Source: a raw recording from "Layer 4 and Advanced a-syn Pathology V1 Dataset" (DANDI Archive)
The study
Alpha-synuclein preformed fibrils, which seed Lewy-like aggregates, were injected into mouse primary visual cortex (V1), and neuronal calcium was imaged there in vivo months later. The file does not say whether this mouse got fibrils or was a control.

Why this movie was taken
It is one of many runs collected to follow V1 activity, not chosen for what it shows. Live Scnn1a-Cre:GCaMP8s mouse 1086, 3 months after injection, in a visual stimulation run labelled DG (read as drifting gratings; stimulus times not stored). Two-photon imaging of GCaMP8s, targeted mainly to layer 4 excitatory neurons; it brightens when they fire and does not label aggregates. Left: fluorescence. Right: dF/F in the same field against each pixel's 30th percentile in this clip, black 0% to white +57%; fine speckle is noise, embossed edges are tissue motion. The clip is raw frames 290-889 of 1500 at 10 Hz, four averaged per frame (0.4 s), 0 to 59.6 s on the clip's own clock. Frames were rigidly aligned (largest shift 5 px) and smoothed; bleaching was not corrected. Scale not recorded; the picture may be rotated or mirrored.

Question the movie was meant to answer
Which labelled cells, if any, change in brightness during the run, when, and are any changes shared between cells?

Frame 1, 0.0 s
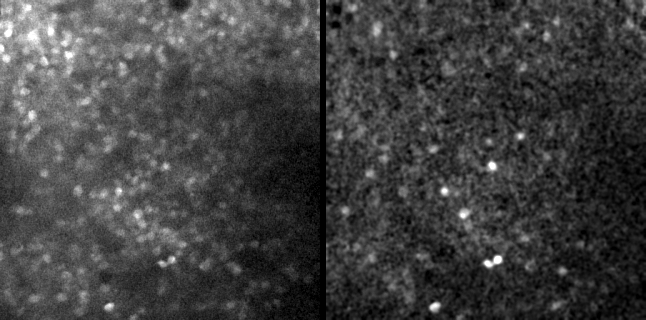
Layer 4 excitatory neurons of mouse V1 are the cells on view, reported by GCaMP8s, which brightens when calcium enters through voltage-gated channels during spiking. These cells take visual input from the thalamus and, with strong local recurrent connections, pass it on to other cortical layers. In other studies of mouse V1, a drifting grating drives sparse subsets of neurons according to orientation and receptive-field position, while arousal and running change response strength. The run asks which cells fire, when, and whether neighbours fire together. Fibril-seeded synuclein aggregates could alter that through synaptic or excitability changes, but this mouse's treatment is unknown and aggregates are unlabelled.

At this moment a few neurons are strongly active inside a weak field-wide elevation. About half a dozen somata stand far above their own baselines: a touching pair, a few scattered cells nearby, and another toward the field's edge, while a couple of dozen more are weakly raised. Most other labelled neurons, and the tissue between them, sit only about 10% above baseline, and several of the brightest in the fluorescence image are at or below it, so their steady glow probably reflects expression level, resting calcium or optical access rather than current firing. The pair may share input, but one frame cannot show this, nor whether a grating is on. The dark, cell-free gaps are probably blood vessels or their shadows.

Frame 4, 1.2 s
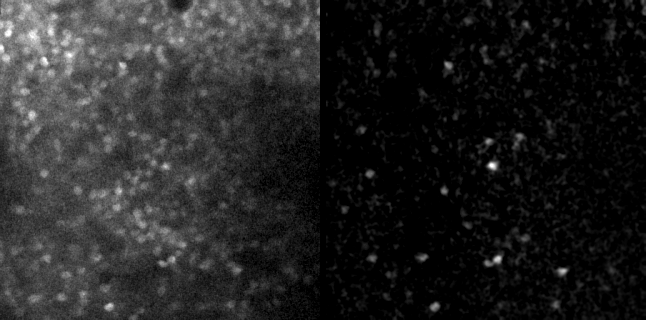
The network is coming down from a broadly shared but weak elevation. Diffuse signal between the somata falls steadily, from about 11% above baseline at 0 s to baseline by 1.2 s. It probably reports calcium in many unresolved dendrites and axons, plus out-of-focus cells, subsiding after common visual or arousal-related drive; slight axial motion could contribute.

Individual neurons do not simply follow this decline. The touching pair diverges: one soma loses over half its signal while its partner stays bright. A soma above them loses nearly all of its signal, consistent with reduced firing and calcium clearance, while a central neighbour stays strongly bright, suggesting continued spiking. Another cell peaks near 0.4 s and decays. A few others, including one beyond the pair, hold or gain slightly as the background drops, so their signal is probably local firing. Shared decline thus coexists with cell-specific timing, perhaps from different tuning or inputs; no stimulus onset or offset can be assigned.

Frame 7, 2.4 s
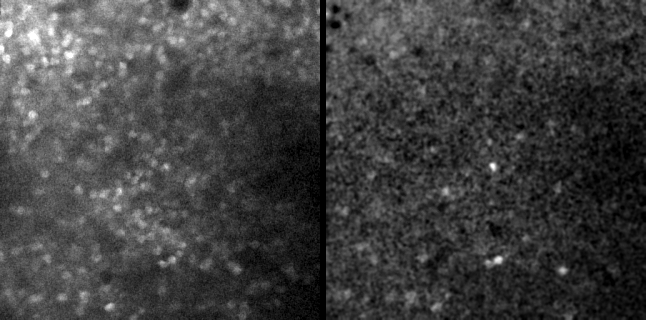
The network swings back from a trough into a second shared elevation. Diffuse signal bottoms out near 1.6 s, begins returning at 2.0 s and fills most of the field by 2.4 s, strongest across the cell-rich upper part and weakest along the dim side. Nearly every labelled soma gains about the same 15% as the tissue around it, so this is a common change rather than the firing of distinct cells. A shared input, such as visual drive or arousal with movement, could raise calcium in many fine processes at once, or blood flow and optics could change brightness overall. A few bright corner somata look dark only because they have stayed below their own baselines since the clip began; they brighten here too, but less than their surroundings, so they are not evidence of a sudden focal shift.

The central neuron remains bright throughout, consistent with sustained spiking independent of the background. Several scattered somata active at 1.2 s fade by 1.6 to 2.0 s, consistent with brief bouts ending. Both cells of the touching pair dim, then brighten by more than the background gains, so their recovery probably includes new firing.

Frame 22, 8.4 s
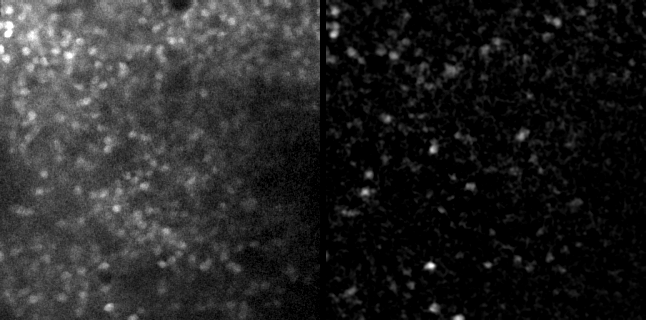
The network recruits many more neurons into a shared active episode, then falls back over about a second. Background signal dips at 3.2 s, recovers by 3.6 s, dips again at 4.4 s and stays high from 4.8 to 7.2 s, while scattered somata join progressively, many in the cell-rich upper part: some 30 to 55 stand above their surroundings from 5.2 to 8.0 s, most near 6.8 s. That is more than independently timed bouts would give, so common visual or arousal-related drive is plausible, although edge artefacts around 6.4 to 7.2 s suggest slight movement as well.

The cells keep their own timing. The central neuron fades by 5.6 s, so its apparently sustained spiking was a finite bout, while a neuron nearby brightens by 4.0 s and stays raised through 7.2 s. The touching pair trades dominance, one soma overtaking the other by 5.6 s, so these neighbours do not simply fire together.

Between 7.2 and 8.4 s the background falls to baseline and the pair fades, one soma lagging the other. Calcium clearance after drive ends could explain this. One soma in the lower field brightens at 7.6 s and stays bright against the fall, probably through local firing.

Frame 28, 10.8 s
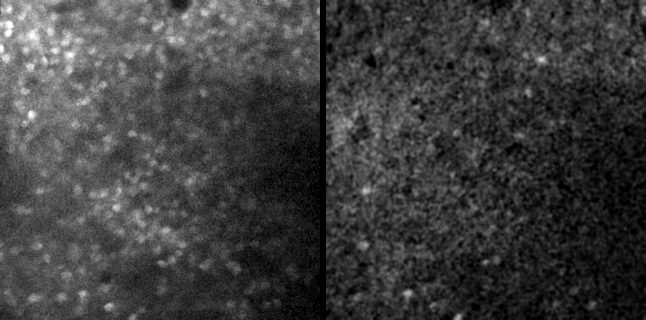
The network finishes quieting, then enters another field-wide rise that by 10.8 s has recruited few neurons. Over a dozen somata still raised at 8.4 s fade by 9.2 s, and 9.6 s is the quietest point, consistent with firing ending and calcium clearing. One soma at the field's edge stays bright throughout, so its activity probably outlasts the shared episode.

Two adjacent neurons brighten from 10.0 to 10.4 s while their surroundings stay near baseline, which suggests local firing, possibly from shared input, and an upper neuron climbs from 10.4 s well above its background. Diffuse signal meanwhile returns first in the lower field, then on the dimmer side, and covers nearly everything by 10.8 s. Almost all labelled somata gain about the same 20% as the tissue round them. Synchronous input to fine dendrites and axons could produce this; blood-flow changes, which alter even calcium-insensitive GFP in mouse cortex (PMC12119086), are another possibility. Small dark spots mark cells that rise less than their surroundings, and soma contrast does not fall, so a focal shift is possible but not clearly shown. The spatial order need not mean a travelling wave of activity.

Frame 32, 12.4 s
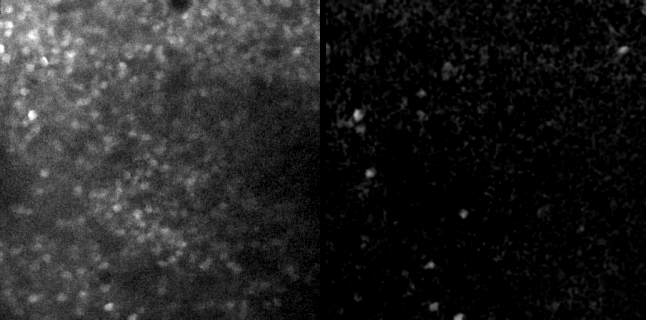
Individual neurons join late in this shared elevation, then outlast it. Background signal stays raised through 11.2 s with few distinct somata; by 11.6 s about a dozen stand out, including a central neuron, a loose group near one side and a cell by the opposite edge. Recruitment is still sparse, and the similar onsets hint at common drive, visual or arousal-related, although so few cells could also coincide by chance.

Background then drops quickly, falling to or below baseline across most of the field by 12.4 s, while several somata remain clearly raised, so their signal cannot be only a field-wide offset. The central neuron peaks around 11.6 to 12.0 s and fades, consistent with a brief bout, whereas a side-group neuron brightens strongly only at 12.0 s. Nearby, one soma raised since 10.8 s dims as its neighbour, newly bright at 11.6 s, persists, so even adjacent cells keep different timing.

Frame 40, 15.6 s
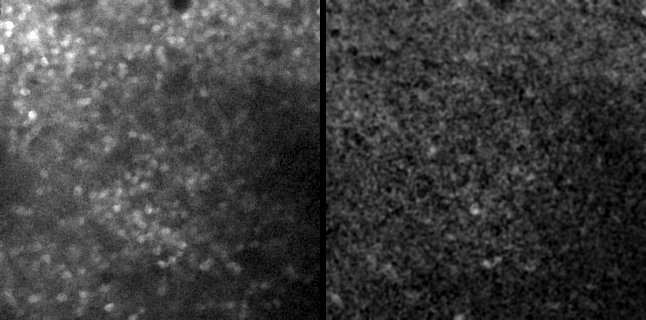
The network finishes its previous bout, then different neurons become active under three further field-wide rises. The bright side-group neuron and its neighbour hold through 12.8 s but nearly fade by 13.6 s, consistent with spiking ending and calcium clearing. A few edge cells outlast them, and one at the lower border remains raised at 15.6 s.

The touching pair that was bright at the clip's start now returns. As the field reaches its trough one soma is already faintly raised; both stand out by 14.4 s, peak around 14.8 to 15.2 s and persist, suggesting repeated local firing, possibly from shared input. Another neuron stays raised from 14.4 s, and one near the centre appears at 14.8 s, weakens, and is distinct again at 15.6 s.

The diffuse signal jumps at 14.0 s and drops by 14.4 s, rises again at 14.8 s while one cell-rich upper corner lags behind, then fills the field at 15.6 s. Few somata join strongly, while most labelled cells rise along with their surroundings. Synchronous input to fine processes remains possible; dark edges beside upper cells leave room for slight movement but do not show that it drives the rise.

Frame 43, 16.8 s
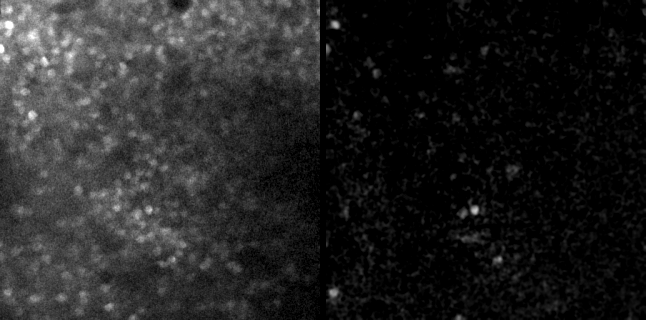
The network comes out of its shared elevation while a few neurons keep firing. Diffuse signal falls first in the lower field and on the dim side at 16.0 s, lingers in the cell-rich upper part at 16.4 s, and is near or below baseline almost everywhere by 16.8 s. Calcium clearing from fine processes could explain this. Adjoining dark and bright edges beside corner cells at 16.0 to 16.4 s suggest slight motion there, so the brightening of a corner soma is uncertain, although it stays raised at 16.8 s after the background has gone.

The neuron that became distinct near the centre at 15.6 s brightens strongly at 16.0 s and stays bright as the background vanishes, which supports real spiking. Its touching neighbour joins clearly at 16.4 s, then fades by 16.8 s, so their bouts overlap without matching. In the recurring touching pair lower down, one soma fades while the other persists, which again argues against simple co-firing of neighbours. A soma near the lower corner stands out only at 16.8 s.

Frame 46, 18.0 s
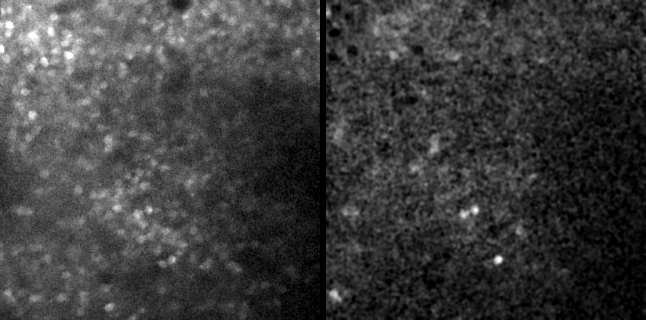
The network reaches its quietest point at 17.2 s, then a few neurons resume firing before another field-wide rise. The central soma dims but stays raised at 17.2 s, while its touching neighbour remains faint. By 17.6 s the neighbour begins to recover, and by 18.0 s it nearly matches its partner; one soma of the recurring touching pair lower down also strengthens at 17.6 s. The background is still low then, so these rises probably reflect renewed spiking, perhaps from shared input. The neighbour's earlier fade was thus a pause or weakening between bouts. A lower-corner soma stays raised throughout, apparently independent of the background.

Diffuse signal then jumps within one frame at 18.0 s, least on the dim side. Over 90% of labelled somata rise with it, by about the same 11% as their surroundings, so common drive to fine processes or a general brightness change is possible. Several corner somata look dark because they rise less than the tissue around them, not because they lose signal, so a focal shift is not required. The central pair and the lower soma gain more than the field does, so their further brightening probably includes firing; the few newly raised patches in the upper and middle field are uncertain.

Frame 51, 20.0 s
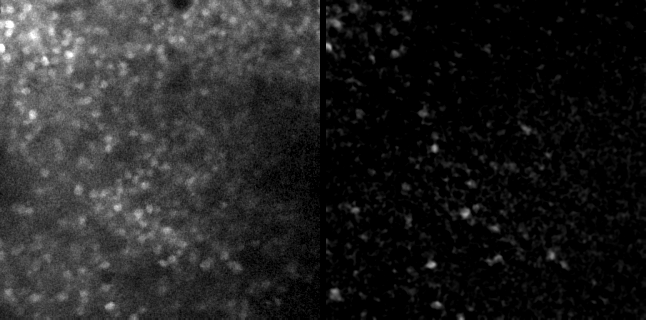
The population leaves its shared elevation gradually, while a few neurons run separate bouts through the decline. Diffuse signal holds at 18.4 s, weakens from 18.8 s and is near or below baseline by 20.0 s, lingering longest on the side away from the dim tissue. This slower fall fits waning common input and calcium clearance.

One uncertain mid-field patch at 18.0 s now resolves into a soma that brightens at 18.4 s, stays strong through 19.2 to 19.6 s as its surroundings darken, then fades, which supports real spiking; it is the mid-field neuron that was raised at 14.4 s. In the touching pair lower down, the second soma joins the first at 18.4 s; both persist to 19.2 s and fade by 20.0 s, a largely overlapping bout suggesting shared input. A lower-corner soma also peaks at 18.8 to 19.2 s and then declines. The central pair again separates: one soma dims from 18.4 s to near background by 18.8 to 19.2 s while its partner persists, then it brightens at 19.6 to 20.0 s against a low background as the partner fades, probably through renewed firing.

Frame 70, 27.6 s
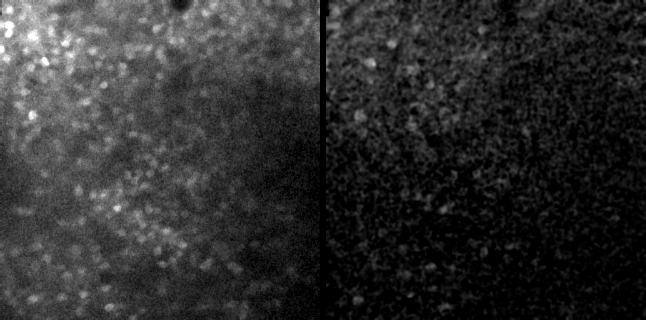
The population falls quiet, then strong firing in a few neurons coincides with another field-wide elevation. Most somata raised at 20.0 s are faint by 21.2 s. By 22.4 s two separate neurons in the lower-central cluster rise far above the elevated background, and the stronger is also obvious in fluorescence, so intense spiking is likely, perhaps from shared visual drive. Both weaken by 24.0 s. One soma of the touching pair in the lower field fades over the same interval while a different lower neuron becomes bright, and by 24.4 s several neighbouring neurons in one upper corner are strongly active, so active cells turn over under successive shared swings.

Diffuse signal is gone by 24.8 s and reaches a deeper trough than at 21.2 s, lowest at 26.0 s. Residual somata are still visible at 25.2 s but have vanished by 26.0 s. Ending input and calcium clearance fit.

A modest rise from 26.4 s becomes regional by 27.6 s, favouring the cell-rich upper side. One corner neuron from the 24.4 s group decays to baseline at 26.0 s and is raised again from 26.4 s, so it fires in separate bouts, and a few cells join it.

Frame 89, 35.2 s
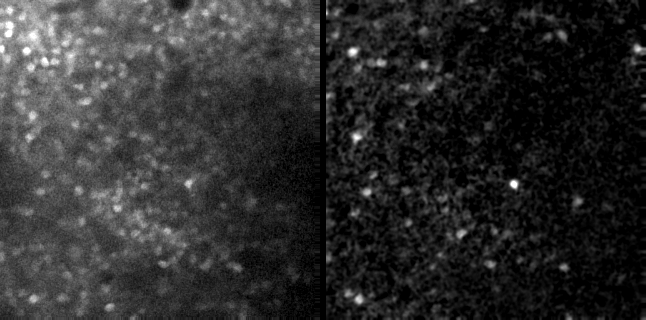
The network runs its clearest recruitment since 5.2 to 8.0 s, then quietens and hands activity to a mostly different set of neurons. Diffuse signal fills most of the field by 28.8 s with few distinct somata. About a dozen stand out strongly by 30.0 s, some also obvious in fluorescence, and roughly forty are above their surroundings at 30.4 to 31.2 s, more than independently timed bouts would give. Strong spiking under common visual or arousal-related drive is therefore likely, and it again outlasts the background's peak.

Membership turns over within the episode: by 31.2 s one upper soma has weakened while the cell below it stays bright and others join. In the lower-central cluster, one of two close somata fades before the other.

Most of this is gone by 32.8 s, fitting calcium clearance after drive ends. A corner neuron, modestly raised before, instead brightens strongly against the trough and persists through 35.2 s, so its firing is probably local. Background returns briefly at 33.2 s and again at 34.4 s, each time with a few dozen weakly raised somata, and is already waning when a mid-field neuron that was only weakly active near 31 s lights up intensely at 34.8 to 35.2 s, visible in fluorescence too. Changes along the jagged field edge may be motion.

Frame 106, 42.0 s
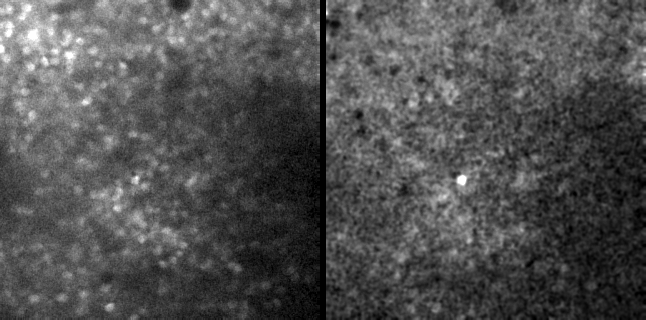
The network finishes its scattered firing, passes through two troughs, and ends with one intensely active neuron inside another field-wide rise. By 36.4 s the background has collapsed, yet an upper-corner neuron stays bright and its neighbour has risen to match it, so both are probably spiking, perhaps from shared input. The intense mid-field neuron has already weakened, and the corner pair fades to a weak residue by 37.6 s, consistent with brief bouts and calcium clearance. The field is at its lowest at 36.8 s.

Diffuse signal then rises first in the lower-central cluster, with few strong somata, before spreading by 38.4 s, and the mid-field neuron partly recovers. Local synaptic drive to fine processes could explain this, though dark-edged cells leave slight motion possible. After it subsides, an upper neuron brightens at 39.6 s and stays raised through the second, slightly shallower trough at 40.8 s, so its firing is probably local.

A central soma climbs from 41.2 s and by 42.0 s far exceeds the elevated background and stands out in fluorescence too, supporting strong spiking. Almost every labelled soma also gains signal after 40.8 s, typically about 26% and much like its surroundings, so the wider rise is a shared change; corner somata that look dark have only gained less.

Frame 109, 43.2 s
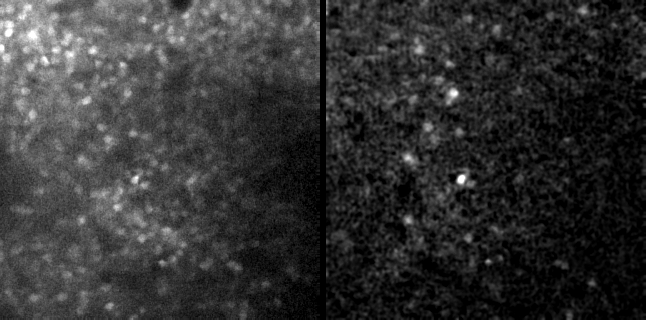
Layer 4 neurons again join late in a shared elevation and outlast it. Diffuse signal stays high at 42.4 s, drops by 42.8 s and at 43.2 s is only about a third of its 42.4 s level, remaining mainly in the cell-rich upper part. The central soma stays intensely bright throughout, although its bright core shrinks slightly by 43.2 s. GCaMP8s signal usually decays within about a second, so this plateau probably needs continued spiking.

A soma above it, barely distinct at 42.4 s, brightens clearly at 42.8 s and persists, with a weaker neighbour touching it. Another to the side strengthens over the same frames, and several fainter somata emerge. Near-simultaneous onsets suggest common drive, probably visual or arousal-related, although this many cells could coincide by chance. The falling background improves their contrast, but the soma above the central neuron gains signal while the tissue around it loses it, so its rise is probably real firing.

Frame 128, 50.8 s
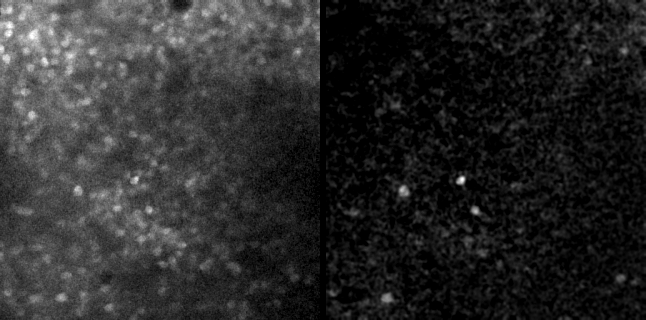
The network winds down its late-joining neurons through one more recruitment, then supports a few long or repeated bouts in otherwise quiet tissue. Diffuse signal rises again at 43.6 to 44.0 s, mostly in the cell-rich upper part. The upper soma raised at 43.2 s has mostly faded by 44.4 s, when different upper cells and one at the side of the field are bright. At 44.8 to 45.2 s some 25 to 30 somata stand out, beyond what independent timing would give; most weaken by 45.6 s, consistent with firing ending and calcium clearing.

The central neuron's plateau also ends, dropping to about half by 45.6 s without reaching baseline, but it strengthens against the 47.2 s trough, weakens at 48.4 s and is strong again from 49.2 to 50.8 s. Renewed spiking is likely, perhaps from repeated visual drive, because its surroundings change little through these swings. At 48.4 s diffuse signal rises mainly in one upper corner. Two neurons near opposite corners of one side stay raised from about 46 s, suggesting sustained firing, and are weaker by 50.8 s.

By then a cell below the central neuron, weak since 47.6 s, has strengthened, and two neurons quiet for several seconds have brightened since 50.0 to 50.4 s, possibly under common drive with little field-wide elevation.

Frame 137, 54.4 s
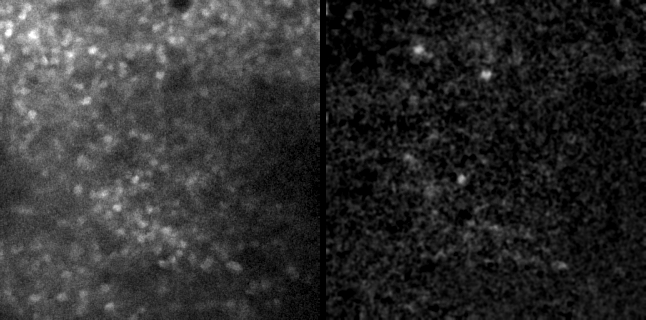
The central neuron sustains one long bout while its co-active neighbours drop out one by one. It peaks around 52.0 s, stays bright through the 52.8 to 53.2 s trough, and weakens from 53.6 s without vanishing. Given GCaMP8s kinetics, roughly 5 s of raised signal probably needs continued spiking. The cell below it is gone by 52.0 s, as is most of the lower-border neuron's signal, while the neuron to its side fades more gradually by 53.6 s. Any common drive at 50.8 s therefore did not produce matched durations, perhaps because tuning or recurrent input differs.

An upper neuron brightens at 52.0 s and remains weakly raised through the trough, supporting a real response although it looks smeared at onset. As background partly returns at 53.6 to 54.4 s, two other upper neurons become distinct, one faintly raised earlier. Common drive is possible, but the field-wide swing could again include a focal shift.

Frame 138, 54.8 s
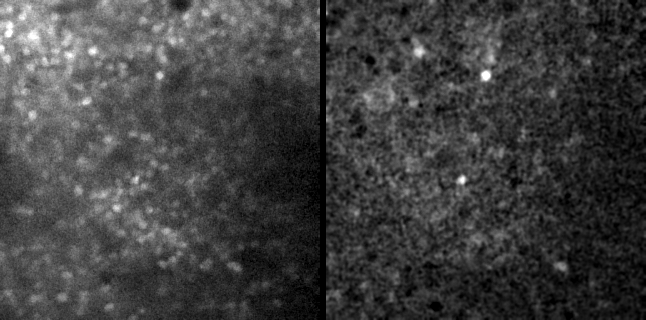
Layer 4 enters another abrupt field-wide elevation, with strengthening activity in one upper neuron as the clearest cellular event. Of the two upper neurons that became distinct by 54.4 s, the one nearer the middle of the field brightens well beyond the rise around it and now stands out in fluorescence too, so it is probably spiking more strongly. Its partner gains no more than its surroundings. The central neuron gains about twice as much as the tissue around it, so its bout continues and probably strengthens, with background offset explaining only part of the recovery. The slightly brighter soma in the lower field changes too little to interpret.

Diffuse signal rises across nearly the whole field within 0.4 s, yet recruits few new somata. Most labelled somata rise by about the same 7% as their surroundings and almost none loses signal. Common drive to fine processes or a general brightness change could do this. Several cell-sized spots, including a soma near the lower border, look dark because they stay near or below baseline while the tissue rises, so a focal shift is possible but not shown. A broad, hazy upper patch, wider than a soma, may be neuropil or out-of-focus cells rather than one firing neuron.

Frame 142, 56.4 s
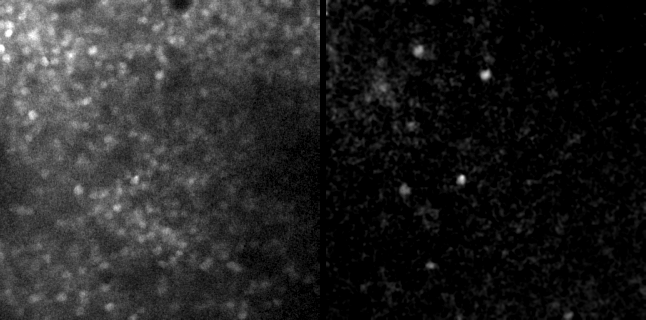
Layer 4 drops out of its shared elevation while three neurons keep firing and two others join. Diffuse signal falls sharply by 55.2 s, wavers at 56.0 s and is at or below baseline across most of the field by 56.4 s, as expected if common input to fine processes ends and calcium clears. The dark cell-sized spots disappear with it, because they were visible only against the raised tissue.

The two upper neurons and the central one stay bright without that background, so their signal was not just a field-wide offset. The stronger upper neuron dims somewhat, consistent with slowing spiking. A neuron beside the lower-central cluster becomes distinct at 55.6 s and persists, and another below it appears at 56.0 s and weakens; their staggered onsets argue against a single synchronous trigger. The lower-field soma fades with the background.

The hazy upper patch briefly resolves into two soma-like spots at 55.2 s and lingers faintly, favouring local activity in several cells and their processes, some probably out of focus.

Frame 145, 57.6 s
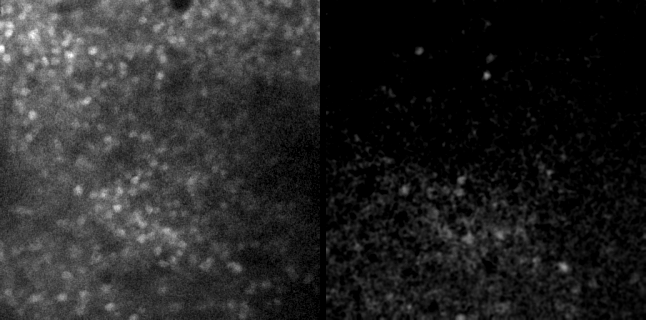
Layer 4 activity shifts from the upper neurons toward the lower field. Diffuse signal appears across the lower half at 57.2 s and persists at 57.6 s, while the upper half sinks below baseline. A uniform offset cannot produce opposite changes. Local synaptic drive to processes around the lower-central cluster could, but so could tissue tilt or uneven focal shift.

The earlier bouts end in sequence: the weak lower neuron is gone by 56.8 s, the two upper neurons fade from 57.2 s, and the central neuron holds until 57.2 s, then drops sharply although the tissue just below it is raised. Slowing spikes and calcium clearance fit that best. The neuron beside the cluster dims but remains detectable.

Meanwhile the lower-field soma that faded after 54.8 s re-emerges toward the lower corner at 57.2 s and strengthens, probably through new firing. A spot just below the central neuron and several cluster somata are modestly raised at 57.6 s, too close to the background to call spiking.

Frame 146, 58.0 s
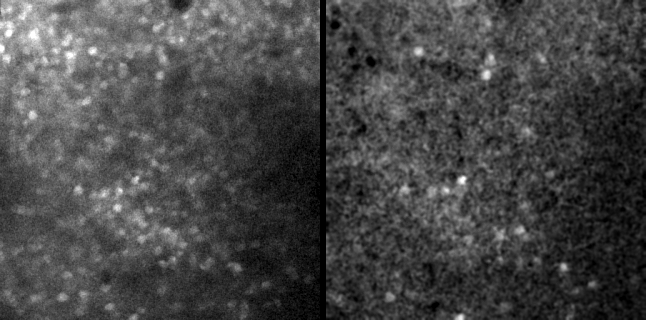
Layer 4 enters another field-wide elevation within one frame, and the central neuron resumes strong activity with it. Its soma gains about twice as much as the tissue around it, which itself rises strongly, so renewed spiking after the drop at 57.6 s is likely. A soma to its lower side also becomes distinct, while the spot directly below it merges into the rising background, so spiking there remains unproven. A lower-border neuron brightens strongly too, and a few weaker cells emerge in the lower field, so some shared drive is possible.

The upper half moves from below baseline to clearly raised, erasing the regional imbalance. Over 90% of labelled somata rise, typically by the same 17 to 19% as their surroundings. Synchronous input to fine processes could contribute, as could a general change in brightness from blood flow or optics. Several upper-corner somata look dark because they rise less than the tissue around them; they do not lose signal and the tissue does not lose contrast, so a focal shift is not clearly shown. The upper neurons gain more than their surroundings, so part of their recovery is probably new firing. The lower-corner neuron stays raised with little change.

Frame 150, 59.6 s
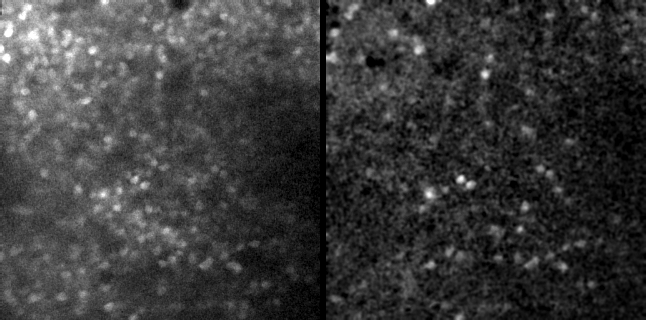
Layer 4 ends the clip with another late recruitment: the shared elevation eases while more individual neurons stand out. Diffuse signal holds through 58.4 s and declines from 58.8 s, but at 59.6 s it is still above baseline, at more than half its peak. Meanwhile the number of somata above their surroundings climbs from under twenty at 58.0 s to about forty at 59.2 to 59.6 s, more than independently timed bouts would give.

The central neuron peaks around 58.4 to 58.8 s, then dims. Its immediate neighbour, only moderately raised at 58.4 s, approaches it by 59.6 s, and a nearby cluster neuron builds through 59.2 s and persists. Another soma to the lower side peaks at 58.4 s and weakens. Staggered spiking under partly shared input would fit. A loose scatter of weaker somata on the dim side and in the lower field emerges from 58.8 s, suggesting common drive, probably visual or arousal-related.

An upper mid-field neuron stays bright as its surroundings fall, which supports real firing. The lower-border neuron weakens, while the lower-corner neuron holds and dims only slightly. Some cells in the upper part of the field remain dark, below their own baselines, so brightening beside them could include slight displacement.

